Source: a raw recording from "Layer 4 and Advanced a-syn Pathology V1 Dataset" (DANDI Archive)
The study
Alpha-synuclein preformed fibrils, which seed Lewy-like aggregates, were injected into mouse primary visual cortex (V1), and neuronal calcium was imaged there in vivo: layer 4 in Scnn1a-Cre:GCaMP8s mice at 3-6 months, and an advanced stage in Thy1-jRGECO1a mice at 11-13 months.

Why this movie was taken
It is one recording of many, not chosen for its content. Live Thy1-jRGECO1a mouse 1163, V1, 11 months after injection; the file does not say whether it got fibrils or was a control. The run is labelled DG (read as drifting gratings); stimulus times are not stored. jRGECO1a is a red calcium indicator in excitatory neurons; it brightens when they fire and does not label aggregates. Left: fluorescence, fixed contrast. Right: same field, dF/F above each pixel's 30th percentile in the clip, black 0% to white +68%; fine speckle is noise, embossed edges are tissue motion. The clip covers 0 to 59.6 s in 150 frames, each averaging 4 raw frames (10 Hz), so about 0.4 s apart. Frames were rigidly aligned (largest shift 5 px), downsized and smoothed in time and space, so brief or faint events may be blurred. No bleaching correction; scale not recorded; orientation may be rotated or mirrored.

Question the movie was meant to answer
During the visual stimulation run, do neurons in this field change in calcium signal, and if so where, when and how strongly?

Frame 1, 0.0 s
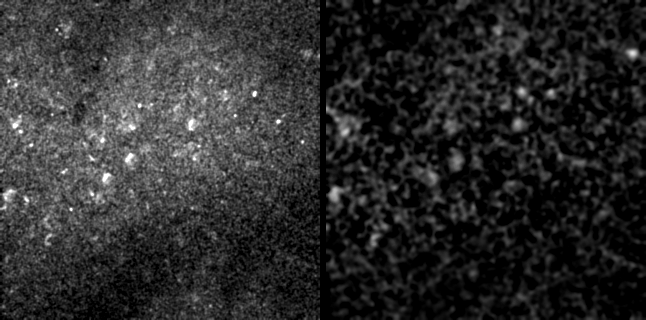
This is a patch of primary visual cortex in a live, aged mouse, where excitatory neurons carry jRGECO1a among unlabelled inhibitory cells, glia and vessels. Visual signals arrive through the thalamus and layer 4 and spread through local excitatory connections, with inhibition limiting the response. When a neuron fires, voltage-gated channels admit calcium, which binds the indicator's calmodulin domain and brightens it; pumps and buffers then clear the calcium over hundreds of milliseconds or longer. Drifting gratings should therefore recruit subsets of cells tuned to particular orientations and directions. The study asks whether synuclein pathology alters this activity, but this mouse's treatment is unknown.

At the start, the population is mostly quiet. Only a few soma-sized patches sit modestly above their own baseline, including two neighbouring cells left of centre, cells at the left edge and one near the upper right edge, most matching bright bodies in the fluorescence. They may be firing sparsely or still clearing calcium from earlier spikes; one frame cannot say which. The small, intense puncta that lack matching dF/F are probably indicator held in lysosomes, known for jRGECO1a, or age-related lipofuscin, so their brightness does not report activity. The diffuse glow is probably labelled dendrites and axons.

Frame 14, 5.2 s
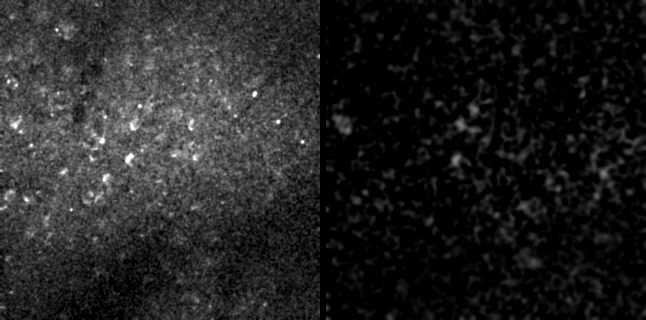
Individual excitatory neurons fire in turn here, while most of the population stays near baseline. A cell just right of centre brightens sharply by 0.8 s and has largely faded by 2.4 s. The upper of the two neighbours left of centre follows at 1.6 s, then a cell lying between these two, which is intense at 2.4–3.2 s. A cell near the upper left builds from 2.4 s to a strong peak at about 3.2 s and is already weakening at 3.6 s, and a weaker neighbour below it remains raised at 4.4 s as the first fades. The cell left of centre rises again at 4.4 s and is still modestly elevated at 5.2 s.

Rises that fade over about a second fit short spike bursts followed by calcium clearance. The scattered, staggered timing argues against a network-wide synchronous event in the somata. It could reflect differently tuned cells answering a visual stimulus, or spontaneous firing; without stimulus times these cannot be separated. The intense puncta stay steady, supporting their reading as non-signalling material.

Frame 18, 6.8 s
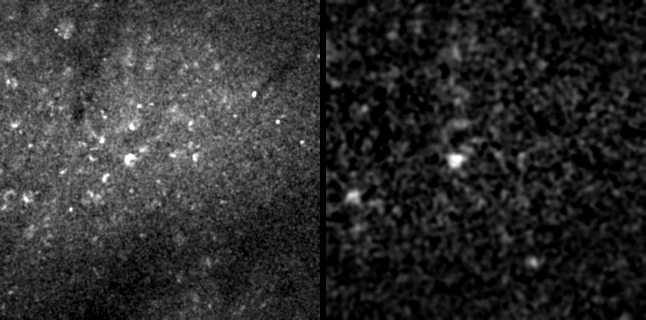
A few neurons climb together over about a second instead of firing in isolated flashes. The upper of the two neighbours left of centre, the same soma that fired at 1.6 s and again at 4.4–4.8 s, falls back at 5.2 s, then rises at each step from 6.0 s to its strongest level at 6.8 s. A cell near the lower left edge climbs alongside it from 6.0 s, and one at lower right is brightest at 6.4 s and slightly weaker by 6.8 s. A steady climb suggests repeated spikes adding calcium faster than it is cleared, as sustained visual drive could produce. Shared tuning or spontaneous coactivity remain possible.

Weak dF/F also starts to spread across the tissue between somata by 6.8 s. The puncta, which should be calcium-independent, keep their contrast and position, so a focus change is unlikely to explain it. Calcium in the surrounding dendrites and axons is the better reading, and it would add only slightly to the much larger somatic rises.

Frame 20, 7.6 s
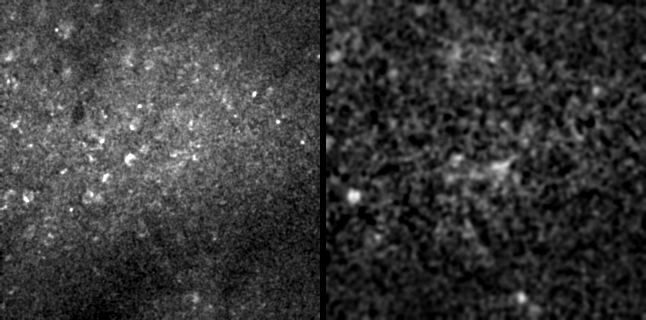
The neurons that climbed together now part ways. The upper of the two neighbours left of centre, strongest at 6.8 s, is still high at 7.2 s and drops steeply by 7.6 s, so its firing has probably slowed or stopped and calcium clearance dominates. The cell near the lower left edge peaks at 7.2 s and stays bright, which suggests continued spiking. The lower-right cell has faded by 7.2 s, while another near the bottom edge goes from faint to clearly active at 7.6 s. This divergence weakens the case for one shared drive ending at a common moment.

The tissue between somata brightens too, to about 10% above its usual level at 7.6 s. Dim and bright tissue gain by a similar fraction while the puncta neither dim nor blur, so this is probably calcium in the neuropil, the mesh of dendrites and axons, and not a focus shift. In mouse V1 neuropil answers drifting gratings more reliably than single somata do (PMC5519560), although arousal could also raise it. Just right of centre, an elongated, tapering signal appears at 7.6 s, probably an obliquely cut soma with its dendrite filling with calcium.

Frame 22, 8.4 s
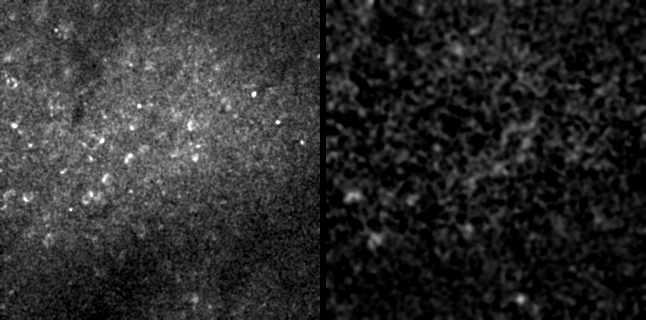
The few active neurons are mostly winding down, while one new cell takes over. The cell near the lower left edge drops sharply by 8.0 s and then holds a weak signal, so its firing has probably slowed, with residual calcium or a few spikes remaining. The bottom-edge cell stays strong through 8.0 s and weakens by 8.4 s. Meanwhile a cell just below and to the right of the lower-left one goes from faint to clearly raised at 8.4 s, continuing the staggered firing.

The tapering signal right of centre persists at 8.0 s, then almost vanishes together with most of the surrounding haze. Falling within about 0.8 s is well within what calcium clearance allows, as jRGECO1a in Thy1 mice can halve in under 0.2 s once spiking stops (PMC6181368). Puncta look the same before, during and after, so a process and its neuropil filling with calcium and emptying again explain this better than a labelled structure crossing the focal plane. Since movement and arousal also raise V1 activity, a visual cause is plausible but not shown.

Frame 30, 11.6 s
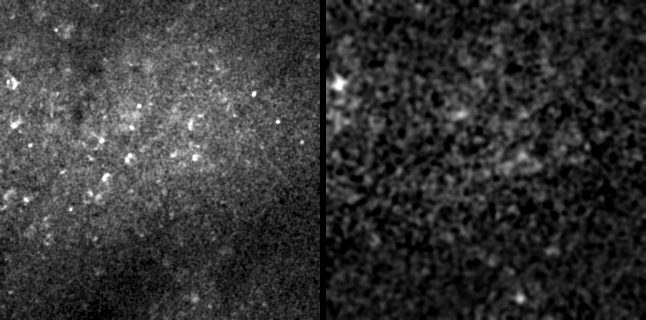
Two neighbouring neurons near the lower left fire together, then activity passes to other cells. The lower-left cell, which had seemed to be winding down, rebounds by 8.8 s as the cell below and to its right strengthens; both are strong at 9.6 s. The first fades sooner, while the second stays visible at 10.4 s and is nearly at baseline by 11.6 s. Renewed bursts followed by calcium clearance explain this; shared input is possible, but one joint episode cannot show shared tuning.

Around 10.8–11.2 s a new, scattered group brightens, including two cells just right of centre and one left of centre. Most weaken by 11.6 s, as the left-edge cell peaks and the bottom-edge cell becomes active again. The neuropil between somata also brightens, to about 8% above its usual level at 11.6 s, with puncta still sharp, so widespread synaptic and axonal calcium is likelier than a focus shift. This comes four seconds after the rise at 7.6 s, which itself followed a smaller one at about 4 s. Such regular spacing hints at a repeated stimulus, though three rises cannot prove it.

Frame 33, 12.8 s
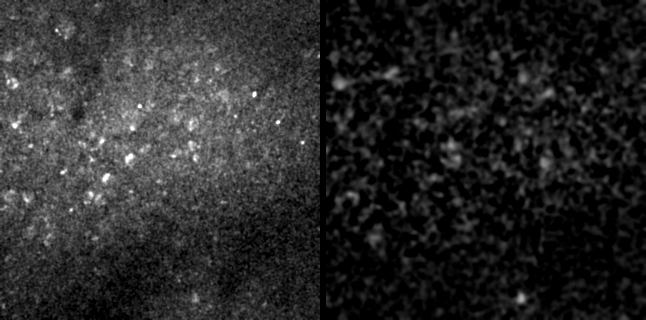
The burst of activity around 11.2–11.6 s subsides while a few neurons keep their own time courses. The left-edge cell stays strong through 12.0 s, then drops stepwise to a weak signal by 12.8 s, as expected when firing slows and calcium is cleared. The bottom-edge cell remains clearly active throughout, so it is probably still spiking. Left of centre, the lower of the two neighbours rises modestly at 12.0–12.4 s, its first clear signal since the start, and fades as weak signal appears around the upper one at 12.8 s. The upper cell fired at 1.6, 4.8 and 6.8 s while the lower stayed quiet, so these adjacent cells are not active in lockstep, which suggests different inputs or tuning.

The diffuse signal falls abruptly between 12.0 and 12.4 s. Puncta and cell outlines are as sharp before the fall as after it, so subsiding neuropil calcium is the likeliest reason. Faint patches emerging at upper left and upper right may be weak firing.

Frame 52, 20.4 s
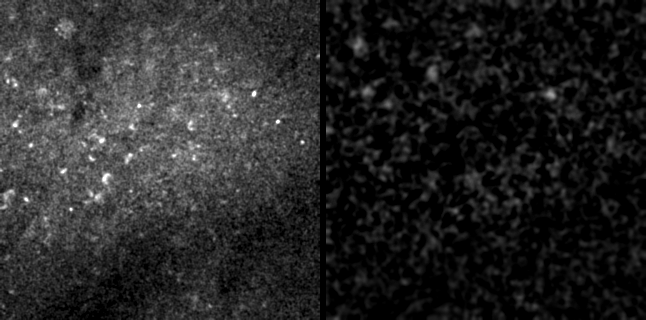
A few neurons keep taking turns firing against a mostly quiet population. The bottom-edge cell stays active through 16.0 s, brightest at 15.6 s, and is undetectable by 16.8 s, so its long run of spiking has probably ended and its calcium has cleared. The lower-left cell that fired at 7.2 and 9.2 s is raised again at 13.2–15.2 s, and the lower of the left-of-centre pair fires briefly around 16.0 s. The strongest event comes at 18.0–18.4 s in a cell above that pair, with another near the lower left bright alongside it. The lower-left one has nearly faded by 19.2 s, while the upper one remains visible. The upper cell was also raised at 13.6 and 15.2 s but not at 16.8 s, suggesting separate bursts, perhaps to repeated input.

The neuropil swings too. It rises at 15.6 and 19.6 s, keeping to the roughly four-second spacing seen from 7.6 s, which suggests regular visual drive. Between these rises, at 16.8–17.2 s, it falls everywhere to about 10% below its usual level. Puncta and rings keep their sharpness, so this is probably a brief drop in synaptic and axonal activity and not a focus change. By 20.4 s, modest signals remain in several upper somata.

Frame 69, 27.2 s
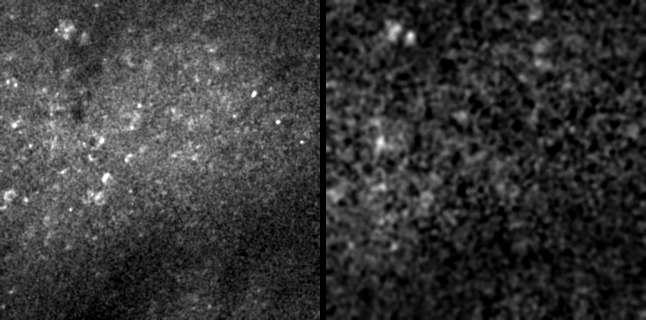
Brief firing keeps moving between sparse neurons, with a neighbouring pair near the upper left now active together. The larger of the two, apparently the soma that fired at about 3 s, brightens weakly and alone at 22.4–23.2 s, is quiet at 24.0–24.8 s, then returns strongly at 26.0 s with its smaller neighbour. By 27.2 s the neighbour has the stronger dF/F, so their spiking or calcium clearance differs even though they may share input. Other bursts come and go separately: an upper-left and an upper-right cell at 21.6 s, left-edge cells at 23.6–24.0 s, and one just left of centre at 26.0 s, which is only weakly raised by 27.2 s. Such quick falls fit short spike bursts, driven by gratings or spontaneous.

A broad dF/F rise follows at 27.2 s, after a smaller one near 24.0 s, again about four seconds apart. Puncta still hold their contrast, so widespread dendritic and axonal calcium explains it best. An elongated patch on the left brightens within it, perhaps a process or an obliquely cut soma. The upper-left pair was already bright before this haze, supporting real firing.

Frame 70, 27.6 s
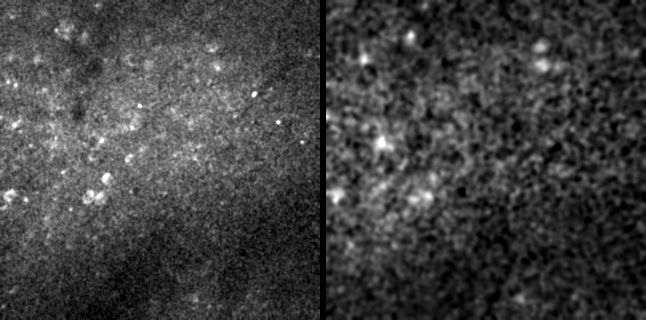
Several scattered excitatory neurons now brighten within one 0.4 s step, a more coincident recruitment than the usual turn-taking. An upper-left cell goes from baseline to clearly raised, two adjacent upper-right cells strengthen from faint signals, and a cell at the lower left edge, the neighbouring somata at lower left and a bottom-edge cell rise too. Most of the population still does not join.

The neuropil climbs with them, to about 13% above its usual level, well above earlier rises. It arrives on the four-second spacing followed by the rises at 11.6, 15.6, 19.6 and about 24 s, so common visual input on a regular cadence is a good candidate, perhaps boosted by arousal; neither stimulus nor arousal is recorded here.

In the upper-left pair, the larger cell drops to near baseline while its smaller neighbour stays bright, so their shared episode ends unevenly. The elongated left patch becomes brighter and more compact, with short tapering extensions, which could be a soma with proximal dendrites. Fine detail is only slightly softer than before, so focus can account for little of the joint rise, and the different changes in adjacent cells favour real firing.

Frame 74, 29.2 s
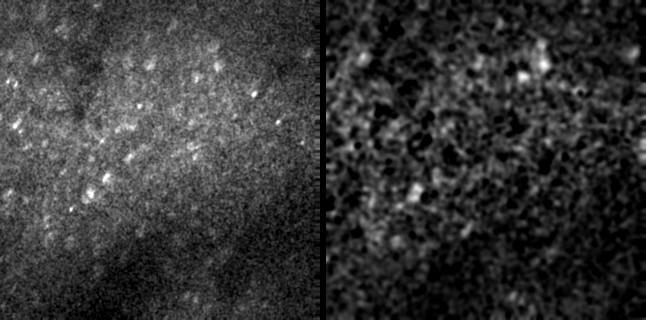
The joint recruitment breaks up into separate time courses. The upper-left cell that had just switched on holds a strong peak at 28.0–28.8 s and is fading but still clearly raised at 29.2 s, a sustained burst giving way to calcium clearance. The bottom-edge cell peaks at 28.0 s and fades over the next second. Activity then shifts to the upper right, where one cell stays bright and an adjacent one joins at 28.8 s. This staggered sequence suggests that any common input was brief, or that these neurons have different tuning.

The elongated left patch weakens at 28.0 s and is gone by 28.4 s. In Thy1 mice jRGECO1a can halve in under 0.2 s (PMC6181368), so calcium clearance could do this, but a genuine focus shift now begins as well, so the cause stays open. From 28.0 s to 29.2 s puncta lose up to about a fifth of their contrast, lower-left bodies lose their ring-like outlines and new bodies appear in upper tissue. This drift probably shapes part of the lower-left and upper-right changes. A tapering signal left of centre comes and goes by 29.2 s, possibly dendritic.

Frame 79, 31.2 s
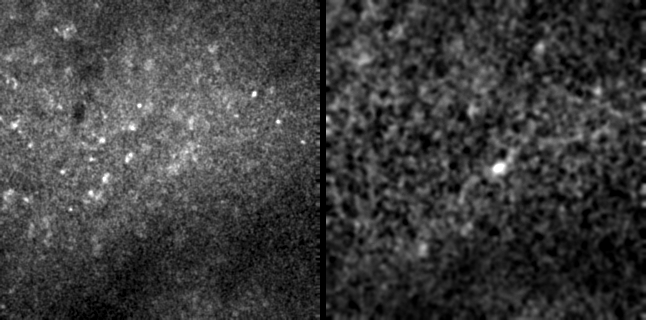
One neuron just right of centre becomes the strongest responder as activity elsewhere winds down. Its signal is faint and elongated at 30.0–30.4 s, strengthens at 30.8 s and is a compact, bright body by 31.2 s. A tapering extension runs to its upper right, and a fainter curved process lies on the opposite side. This looks like a soma with dendrites, with calcium building up through repeated spikes. It lies at the same spot as the tapering signal of 7.6–8.0 s, so it is probably the same cell responding again, and both responses accompany a broad neuropil rise.

That neuropil signal never fully fell after 27.6 s and climbs again by 31.2 s, close to four seconds later, in keeping with repeated visual drive.

Other cells follow their own courses. A body below and left of centre peaks at 29.6–30.0 s and is nearly gone by 31.2 s, a lower cell is brightest at 30.4–30.8 s, and one upper-right cell briefly rebounds while its neighbour fades. The firing again looks staggered. However, puncta sharpen over these two seconds as the plane returns towards its earlier level, so refocusing could shape both the lower-left fade and part of the new cell's rise.

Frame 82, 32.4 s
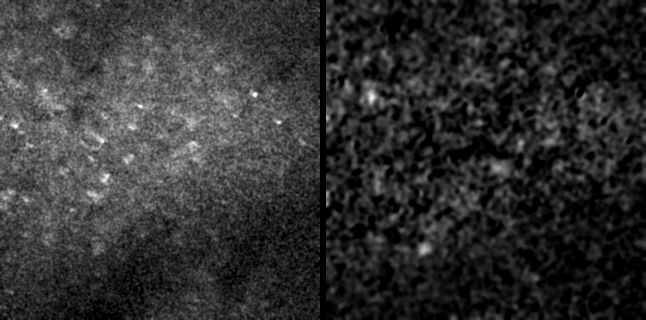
The strong responder just right of centre finishes its burst as an upper-left neuron takes over. The first holds its peak through 31.6 s, when the extension from its upper right brightens into a thin, interrupted path reaching toward the right edge. This fits calcium in the soma and a long dendrite, probably from back-propagating spikes, though the path may combine processes from several cells. The neuropil peaks in the same frame, about 15% above its usual level and four seconds after the peak at 27.6 s, then falls steeply. The soma drops sharply by 32.0 s and is only faint by 32.4 s, as its process also fades.

The upper-left cell appears at 31.6 s, peaks at 32.0 s and stays raised at 32.4 s, while the lower cell keeps a modest signal, probably with continued spiking.

The upper-left rise begins before most of the blurring, favouring real firing. Afterwards puncta smear, losing about a third of their contrast by 32.4 s, and new outlines emerge near the left-of-centre pair. A focus shift therefore probably exaggerates the responder's decline and may boost the upper-left peak.

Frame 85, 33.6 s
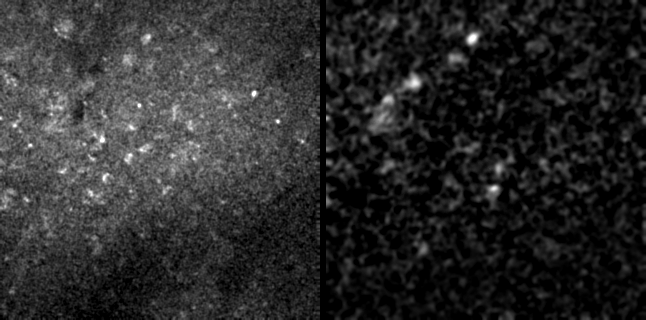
Firing moves to a new set of neurons, strung obliquely from top centre toward the left. The top-centre cell switches on at 32.8 s and is intense by 33.2 s, then stays bright, which suggests a rapid burst with continued spiking or slow calcium clearance. A cell farther down this line builds more gradually to 33.6 s, while others beside it rise modestly. The upper-left cell active at 32.4 s has already faded by 32.8 s, and the lower cell dims more slowly.

Just right of centre, a soma at the site of the earlier strong responder brightens again to 33.2 s and then weakens as a neighbour below it strengthens, so the two do not peak together.

The top-centre onset falls while puncta are at their most blurred, so a displaced focal plane could have helped to bring this cell into view and its rise alone does not prove firing. By 33.6 s puncta have largely sharpened, yet it is still intense, which favours some real calcium. A dark gap, probably a vessel, becomes distinct beside the hazy left patch as the plane returns, so refocusing could also contribute to the later rises along this line, although common visual input is possible.

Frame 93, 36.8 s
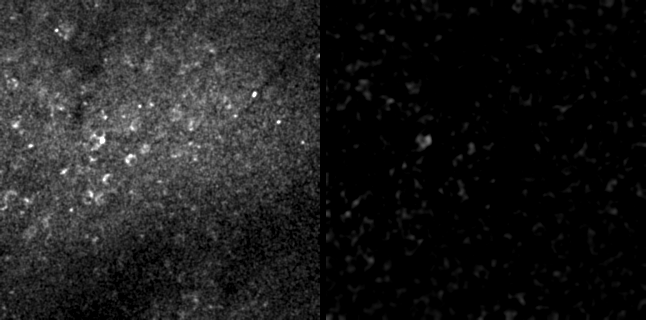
Firing spreads into a left-sided group, then subsides into a nearly silent field. The top-centre cell fades by 34.0 s as a cell just left of centre switches on, brightest at 34.0–34.8 s. By 34.8 s a large upper-left soma, another below it and a neighbour left of centre have joined. These separated onsets resemble sequential spike bursts, perhaps with partly shared visual input. The group weakens from 35.2 to 35.6 s, fitting calcium clearance. The hazy left patch narrows into a tapering signal that outlasts 34.8 s. Puncta are sharp again by 34.0 s, so a soma or dendrite with real calcium is more plausible than at 28 s.

After a small neuropil rise at 35.6 s, four seconds after the last, dF/F collapses everywhere by 36.4–36.8 s, including between somata, to about 9% below the usual level. This repeats the fall at 16.8 s, which also came just over a second after such a rise. Fine detail and puncta stay nearly unchanged, so a broad pause in synaptic and axonal activity is likelier than a focus change; suppression after a stimulus is one guess. One left-of-centre cell remains raised, its faint ring fitting indicator in cytoplasm around a dark nucleus.

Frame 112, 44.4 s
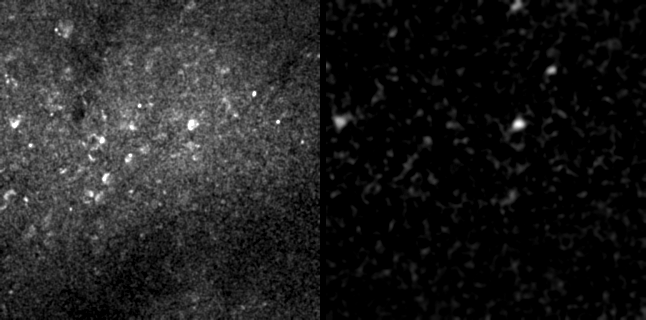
After the near-silence, sparse firing returns and one soma left of centre stays active for several seconds. Already raised at 36.8 s, it is brighter at 38.0 s, weaker at 39.2 s, strongest at 40.4–41.6 s, and back near baseline by 44.4 s. Its ring-like outline persists in the fluorescence, so repeated spike bursts explain its signal well.

At 38.0 s several upper neurons join it as weak dF/F returns to the whole tissue. Puncta stay steady, so this is probably neuropil calcium recovering from the preceding dip, with common input to the upper cells possible.

Firing then passes to an upper-left cell, apparently the large soma active at 35.2 s, which is strong at 42.0–43.2 s and nearly silent by 44.4 s. Its soma brightens while the punctum beside it stays steady, which supports real calcium entry and then clearance. A lower-left cell is bright alongside it at 42.4–43.2 s. From 44.0 s, cells right of centre, at the left edge and at upper right have taken over. The one right of centre is the soma that fired at 0.4–2.0 s, so individual neurons return to firing after long silences, in keeping with brief tuned or spontaneous bursts.

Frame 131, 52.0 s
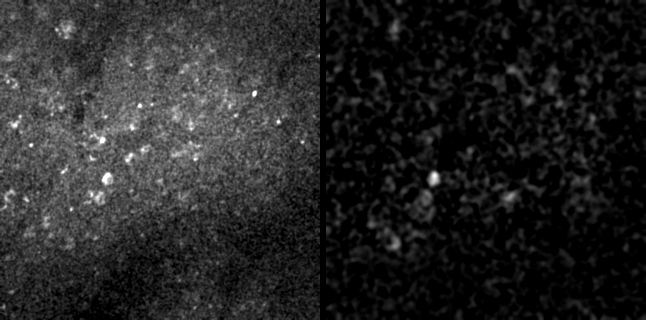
Most of the population stays quiet, but the upper-left neuron fires another strong episode before activity passes to a soma below and left of centre. The field first falls nearly silent again at 44.8–45.2 s, with neuropil about 9% below its usual level and puncta still sharp, a third dip like those at 16.8 and 36.8 s. The three cells bright at 44.4 s are near baseline by 45.6 s. The upper-left cell, the one active at 42.0–43.2 s, is weakly raised at 46.0–46.8 s, builds from 49.6 s to an intense plateau at 50.0–51.2 s, and is faint by 52.0 s. Its adjacent puncta hardly change, which favours renewed spiking and calcium clearance. Its last three strong episodes, near 35, 42.5 and 50.5 s, are roughly 8 s apart, or two of the four-second neuropil cycles, so a recurring preferred stimulus is an attractive guess; spontaneous bursting remains possible.

The bottom-edge cell is active at 48.0 s and gone by 49.6 s. Just below and right of centre, one cell is raised at 46.0 and 49.2–50.8 s, then its near neighbour at 52.0 s, so adjacent cells again differ in timing. The newly active soma, the lower of the left-of-centre pair, has a brighter, fuller body. Weak haze at 47.6–48.0 s probably reflects neuropil calcium.

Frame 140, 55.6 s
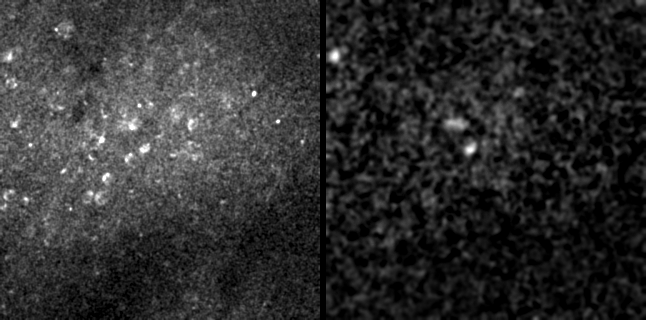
Three separated excitatory neurons begin firing almost together, then keep different time courses. The soma below and left of centre fades to near baseline by 53.6 s as calcium clears. A cell at the upper left edge is faint at 52.8 s. By 53.2 s it is bright, and one above centre and another just left of centre, the soma active at 34.0–34.8 s, have joined it; all three are strong at 53.6 s. Their bodies brighten while nearby puncta stay sharp, favouring real calcium entry. Common input or chance coactivity could explain the timing.

The cell above centre has largely faded by 54.4 s, suggesting a short burst. The other two stay bright through 55.2 s and remain active at 55.6 s, longer than a brief burst would usually last, so they probably kept spiking.

An elongated signal then strengthens beside the cell left of centre, perhaps a soma or dendrite. Broad weak haze builds at the same time, reaching about 4% above the usual level at 55.6 s with puncta unchanged. It fits another neuropil rise on the roughly four-second rhythm, weaker here than at 27.6 or 31.6 s.

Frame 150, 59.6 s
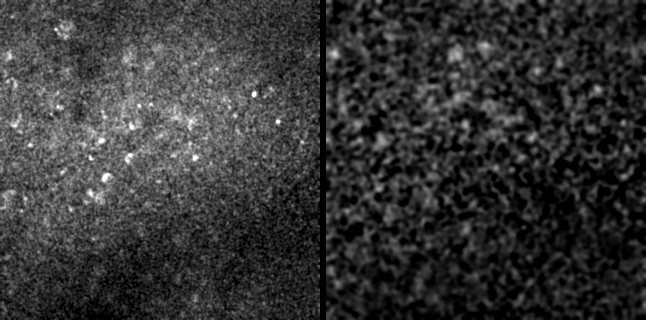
The upper-left-edge neuron sustains the clip's last long episode while other cells fire around it in shorter bursts. It dips at 56.0 s, strengthens again, stays intense from 56.8 s through 58.8 s and is weaker by 59.6 s. Because it stayed raised for over five seconds beside fading neighbours, repeated spiking followed by calcium clearance is likely. The cell just left of centre and its elongated companion disappear by 56.4 s. Three separated lower cells then rise together to 56.8 s, perhaps through common input. At lower left, activity passes from one ring-shaped soma to its immediate left neighbour by 58.4 s, as a bottom-edge cell also brightens. A tapering signal above the left-of-centre pair peaks at 57.2–57.6 s, at the site of the cell active at 18.0 and 26.0 s, so it is probably that soma with a dendrite, although puncta soften slightly at 57.2 s.

Haze returns at 59.2–59.6 s, about four seconds after the last rise, so neuropil calcium is probably climbing again; the heavier speckle of the final frame is noise and weakens the case for new somatic firing.

Overall, somata show sparse, staggered bursts, some strong, over a neuropil rhythm of about four seconds that suggests repeated visual drive. The clip cannot establish grating tuning or a synuclein effect.

